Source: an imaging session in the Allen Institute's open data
# A thin band of mouse visual cortex follows fast motion while most of the column falls quiet

Stripes sweep past a resting mouse at 375 degrees per second. In its primary visual cortex (V1), most neurons become less active than they were in front of a blank screen. Three hundred cells at a depth of 161 µm reveal which of eight directions the stripes took on only about half of trials. Three hundred cells just 42 µm deeper reveal it virtually every time.

That step marks the top of a band, about 200 to 240 µm down in this animal. It is rich in cells that respond promptly to fast motion, and in cells that sharply distinguish one direction of slow motion from its opposite. The session holds two other surprises. Slow gratings leave a second of quiet behind them, whereas fast ones do not. And in the last minutes the cortex three times all but stopped responding to the screen, while remaining as active as before.

## The circuit and the experiment

Visual signals travel from the retina through the thalamus to V1. They arrive mainly in layer 4 and deep layer 3, and spread from there to the upper layers and to layer 5. Along the way, fast signals are lost: in anaesthetised mice, V1 favours slower drift rates than the thalamus that feeds it (Camillo and colleagues, 2020). Recording many depths at once can show where such a loss occurs.

The mouse was a 20-week-old male whose neurons, excitatory and inhibitory alike, made the calcium indicator jGCaMP8s, tethered to ribosomes to keep it in the cell body. A two-photon microscope followed 3,612 neurons in a column 400 µm wide, at eight depths from 39 to 321 µm, about 11 times a second. Activity is given as ΔF/F, the percentage by which a cell's fluorescence exceeds its baseline.

There was no task or reward. The head-fixed mouse watched stripe patterns (gratings) drift in one of eight directions for 2 s, with 1 s of grey between them and occasional blank trials. Two kinds of 14-minute block alternated, each shown twice. In one, gratings drifted at 1 cycle per second (1 Hz, or 25 degrees per second) and contrast varied from 5% to 80%. In the other, contrast stayed at 80% and the drift rate varied from 1 to 15 Hz. Stripe width never changed, so drift rate and speed rose together. Six minutes of grey separated the two halves. The mouse ran on its disc about 43% of the time, in bouts spread across the hour.

Half the neurons were driven, meaning that their best grating in the drift-rate blocks repeatably raised them at least 10% ΔF/F above the blank level. Only 5% passed this test with the trials mismatched. Among driven cells the commonest preference was the slowest rate (47%), as expected of V1. All measurements come from this one mouse, and they omit the last four and a half minutes except where those are described.

## Fast motion is concentrated in a narrow band

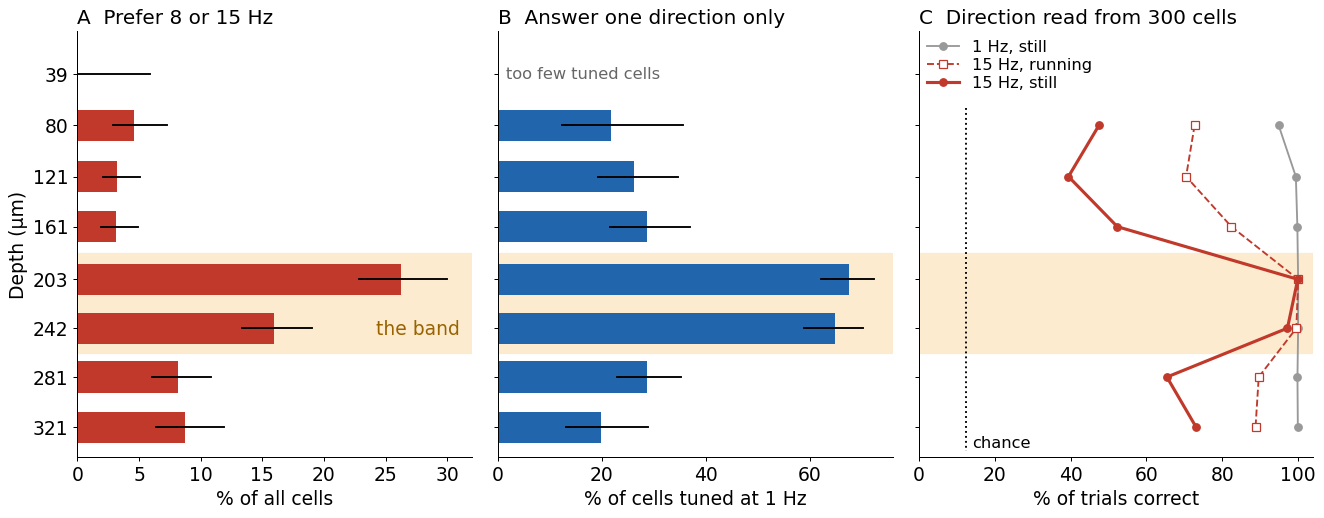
Driven cells that preferred 8 or 15 Hz, here called fast cells, were rare in the upper cortex. They made up 3–5% of neurons at 80 and 121 µm and just 3% at 161 µm (17 of 540). At 203 µm they made up 26% (151 of 570), and at 242 µm 16%. Deeper still, their share fell to 8–9% (panel A; black lines are 95% intervals). The band is therefore somewhere between 40 and 120 µm thick.

The band was also more responsive in general, with 71% of cells driven at 203 µm against 42% at 161 µm. That explains only part of the step, because fast cells were 37% of driven cells at the one depth and 7% at the other.

The depths differed accordingly in what they could report (panel C). With the mouse still, 300 cells from any depth between 80 and 321 µm gave the direction of a 1 Hz grating on 95–100% of trials. At 15 Hz, band cells still gave it on 97–100%. Cells above the band managed 39–52% and cells below it 65–73%, against a chance level of 12.5%.

The band's response to fast gratings also rose sooner. During running, its fast cells reached half their sustained response in about 0.15 s. The scattered fast cells above and below needed 0.31 and 0.33 s. Cells preferring slow gratings showed no such lag, taking 0.18–0.20 s above, within and below the band.

The step is unlikely to be optical. The cells at 161 and 203 µm were imaged at the same instants, with similar noise. The step appeared in all four quarters of the field, in both drift-rate blocks, and during both running and rest. It survived stricter removal of the background glow from surrounding tissue.

The probable explanation is that band cells receive thalamic input directly, and that fast signals pass poorly through the next synapses. The lag outside the band is far longer than a few synapses would add, so it more likely reflects a slow build-up of weak drive.

The band's anatomical identity is a guess. It lies shallower than the usual depth of layer 4, but the depths are nominal, and thalamic axons imaged in other mice branch extensively 150–250 µm down (Zhuang and colleagues, 2021). Cell bodies were already larger at 321 µm (12 µm across, against 10 µm in the band), as they would be near layer 5. The band may be upper layer 4 or the base of layer 3.

## Most tuned band cells are one-way detectors, up to about 4 Hz

The same two depths stood out for a second property, clearest with slow gratings. Call a cell one-way if motion opposite to its preferred direction evokes less than a quarter of its preferred response, both measured above the level for motion at right angles. Among cells tuned to 1 Hz gratings, 65% of 627 in the band were one-way, against 26% of 360 above it and 27% of 338 below it (panel B above).

The typical tuned band cell gave 13% of its best response to opposite motion. Cells above and below gave 49% and 46%, and the gap remained among cells with similarly large responses. All eight directions were well represented. Selectivity for direction was thus sharpest at the presumed input stage and blunter on either side, perhaps because later cells pool inputs that share an orientation but differ in direction.

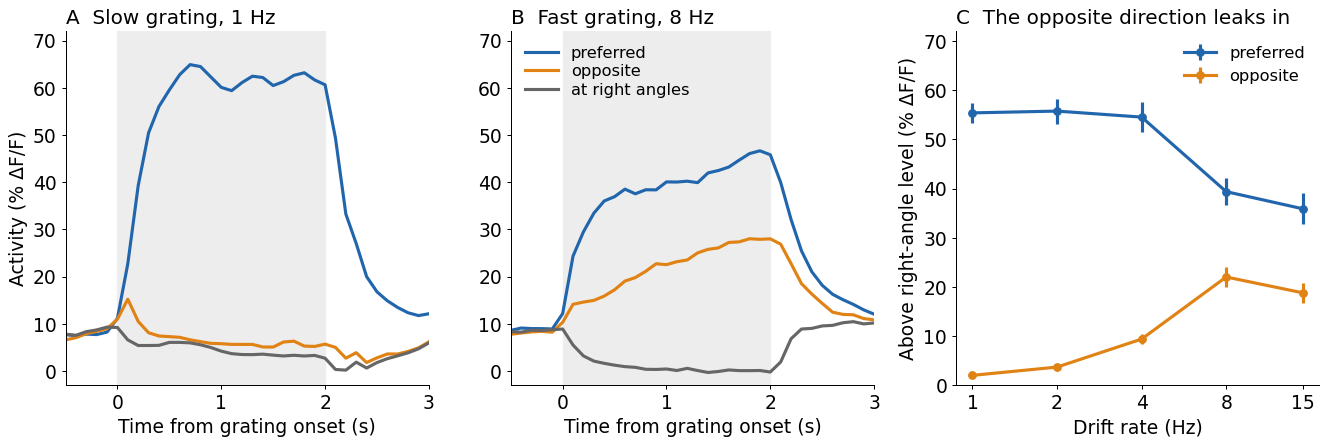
The one-way behaviour had a speed limit. The figure follows 350 one-way band cells, identified in the contrast blocks, through the separate drift-rate blocks. Their response to opposite motion was 4% of the preferred response at 1 Hz, 7% at 2 Hz and 17% at 4 Hz. It then jumped to 56% at 8 Hz and stayed at 52% at 15 Hz.

This was more than a fading of the preferred response. The opposite response itself grew from 2% to 22% ΔF/F above the level for motion at right angles, which remained ineffective. The cells kept their orientation and lost much of their sense of direction, in both the still and the running mouse. Of all band cells tuned at 8 or 15 Hz, only about a third were one-way at those rates. About half of the original one-way cells that still responded retained a twofold bias, which helps explain why the population could report direction.

Other work offers a mechanism. Layer 4 cells can build direction selectivity by combining brief and prolonged thalamic inputs from neighbouring points in space (Lien and Scanziani, 2018). They may also inherit some from direction-selective thalamic axons, which reach the middle layers (Zhuang and colleagues, 2021). A detector that relies on timing should fail once its internal lag approaches half a stimulus cycle, about 60 ms at 8 Hz.

The simplest version, with one fixed lag, predicts that cells reverse their preference at still higher rates. Most did not. Of the cells still responding, 24% favoured the opposite direction at 8 Hz and only 13% at 15 Hz.

## Fast gratings quieten most of the column

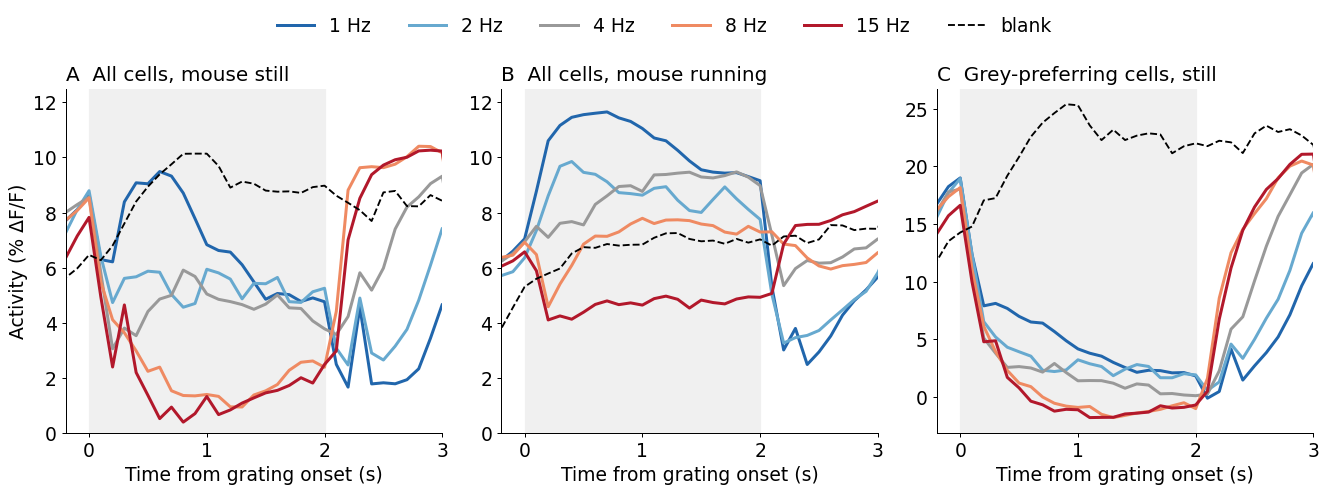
A grey screen was not a state of rest for this cortex. With the mouse still, the average neuron sat at 9.3% ΔF/F on blank trials. It averaged 6.6% during a 1 Hz grating and only 1.3% during a 15 Hz grating (panel A; shading marks the grating). At 15 Hz, 83% of cells fell below their blank level, or 75% with stricter background removal. Even in the band most cells fell. Mean activity dropped at every depth, and proportionally least at 203 µm.

The blank level rests on only 12 trials, and it exceeded the 5.5% seen during the long grey period. Whether slow gratings lower overall activity therefore depends on the reference. For fast gratings the answer is the same either way: 79% of cells also fell below their long-grey level, and only at 203 µm did the mean stay above it.

A group of 245 cells, 7% of the total, was markedly more active on prolonged grey than at any drift rate. These grey-preferring cells sat at 23% ΔF/F on blank trials and dropped to about baseline during gratings (panel C).

A likely cause of the suppression is inhibition that follows fast input better than excitation does. Fast-spiking interneurons receive strong thalamic input and could restrain the whole column while only the best-driven cells escape. The label here does not distinguish cell types, so this remains a hypothesis, and a withdrawal of excitation could also contribute.

## Running lets fast signals spread beyond the band

Running raised the response to a cell's best grating 1.9-fold, and did so in 90% of driven cells. It did not raise mean activity on prolonged grey (5.1% ΔF/F running, 5.5% still). Such amplification of visual responses is well known, and it is accompanied by changes in several classes of interneuron (Pakan and colleagues, 2016).

Fast cells inside the band already responded strongly at rest and gained 1.6-fold, from 64% to 105% ΔF/F. Fast cells outside the band gained 3.5-fold, from 16% to 57%. The amount added was the same, about 40 points, but outside the band it turned a weak response into a strong one. The upper layers' ability to report the direction of a 15 Hz grating rose from 39–52% of trials to 70–82%. The column-wide suppression also eased (panel B), with mean activity of 4.8% at 15 Hz against 7.0% on blank trials.

Running did not favour fast cells as a class, since the gain was 1.7 to 2.1 for every preferred rate. A plausible reading is that fast gratings push band cells well above firing threshold in either state, while their targets sit near it and need the extra drive to respond. Arousal was not measured separately and could be the true cause.

## Slow gratings leave a second of quiet

When a grating vanished, the order of the curves turned over. In the still mouse, 0.4 to 0.9 s after a 15 Hz grating, mean activity had already recovered to 9.9% ΔF/F. After a 1 Hz grating it was only 2.2%. About 60% of cells were reliably quieter after slow gratings than after fast ones (40–50% by stricter measures), and 4% showed the reverse. Running weakened the effect without removing it (7.8% against 3.9% ΔF/F).

The quiet after a strong slow grating had a regular shape. Activity dipped at 0.16 s, rose in a brief burst at about 0.3 s, and sank again. It deepened with contrast: within the contrast blocks, activity in the gap was 6.7% after the faintest gratings and 0.4% after the strongest.

Fatigue of the cells that had just fired cannot be the whole explanation. Grey-preferring cells were nearly inactive by the end of every grating, yet their recovery depended on its rate. They regained half their blank level about 0.3 s after an 8 or 15 Hz grating, 0.55 s after 4 Hz and 0.8 s after 2 Hz. After 1 Hz they were only just reaching it when the next grating arrived, a second later.

This suggests two different brakes. The one applied by fast motion is deep but lets go at once, with a burst of inferred firing at 1.7 times the blank level that may be a rebound or a response to the grating's disappearance. The one applied by slow motion seems to build during the stimulus and outlast it. Somatostatin interneurons respond strongly to high-contrast 1 Hz gratings like these (Millman and colleagues, 2020), so slow inhibition from them is one candidate. Adaptation in the retina or thalamus, which would withdraw background drive from the whole column, fits equally well, and eye movements could not be checked.

## Earlier gratings shift the background and barely blunt the response

The quiet spilled into the next trial only briefly. After an 80% contrast grating, the first 0.8 s of the next response was about 13% smaller than after a faint one. That mostly reflected a lower starting level, since inferred firing fell by only 5%, and the deficit had gone by the response's second half.

Repeating a direction produced no detectable adaptation. In 63 repeats, inferred firing was 99% of that following a change of orientation (95% interval, 94–107%).

The longer context also had a small effect. One stimulus, the 1 Hz grating at 80% contrast, appeared in both kinds of block. Allowing for running, the cells tuned to it were 10% more active in the drift-rate blocks (interval, 5–15%), a difference that was clear only in the still mouse. Their activity went up, down and up again over the four blocks, which steady drift cannot explain.

About half of that difference, 2 of 4 points of ΔF/F, was shared by undriven cells and appeared on blank trials too. The whole column thus ran slightly lower in the contrast blocks, despite their lower average contrast. A steady diet of slow gratings may keep the slow brake partly applied. The remainder could be adaptation specific to slow motion, since adaptation in mouse V1 is greatest when the adapting and test gratings match in drift rate and stripe width (LeDue and colleagues, 2013).

## Preferences held for an hour, then responses cut out

Each cell's tuning changed little. Between the two drift-rate blocks, which began 34 minutes apart, the typical driven cell's responses to the 40 gratings correlated at 0.79. Two sets of trials intermixed in time gave 0.83, so slow change added only a little to ordinary variability. The single best direction was identical in 64% of driven cells, against 68% for intermixed trials. The band's activity patterns from the first block gave the direction of all 189 gratings in the second, up to the 58th minute.

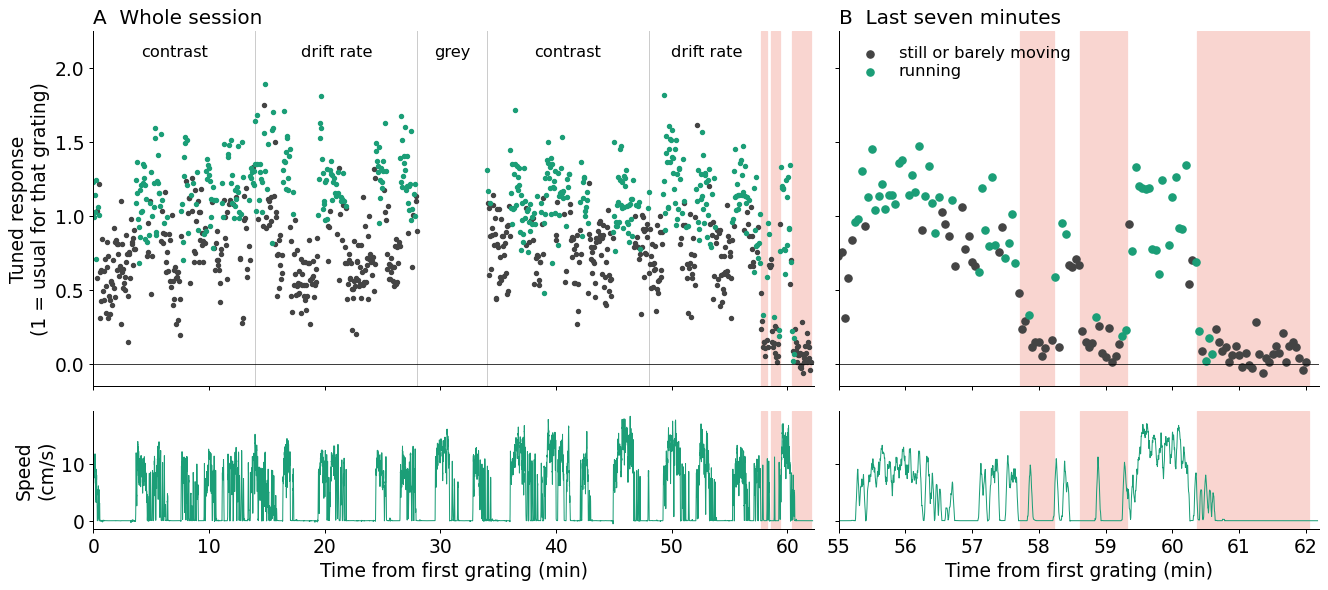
Then the responses collapsed. Each dot in the figure is one trial's response in the cells tuned to that grating. There were three spells (pink), two of roughly 30 and 40 s and a third that had lasted 100 s when the session ended. In them the response in the still mouse fell to about an eighth of its usual size. The band gave the direction of only 13 of 56 gratings, where chance would give 7. Between the spells it recovered within a trial or two and gave 27 of 28, so the cells had kept their preferences.

The cortex had not shut down. Mean activity in the still mouse was 6.2% ΔF/F, against 5.5% earlier in the block, and the brightness of the cells was unchanged. The column behaved much as if it faced a blank screen. Grey-preferring cells stayed at 13% ΔF/F during gratings that would normally have held them at 1%. The pattern of activity across all cells resembled that of the long grey period, with a correlation of 0.75, compared with 0.39 during normal viewing.

The screen was evidently still working. Its timing signal ran on without a fault, and mean activity still dipped, from 6.7% to 4.9% ΔF/F, as the gratings ended. Both recoveries came as the mouse began to run, but sleep alone is a poor explanation, because responses were also lost on eight running trials. The best guess is that the eyelid nearly closed or something covered the eye, though no eye video was available to check. If so, the episode supports the picture from the long grey period. This column stays active with very little visual signal, and gratings change which of its cells are active, raising a few while holding many others down.

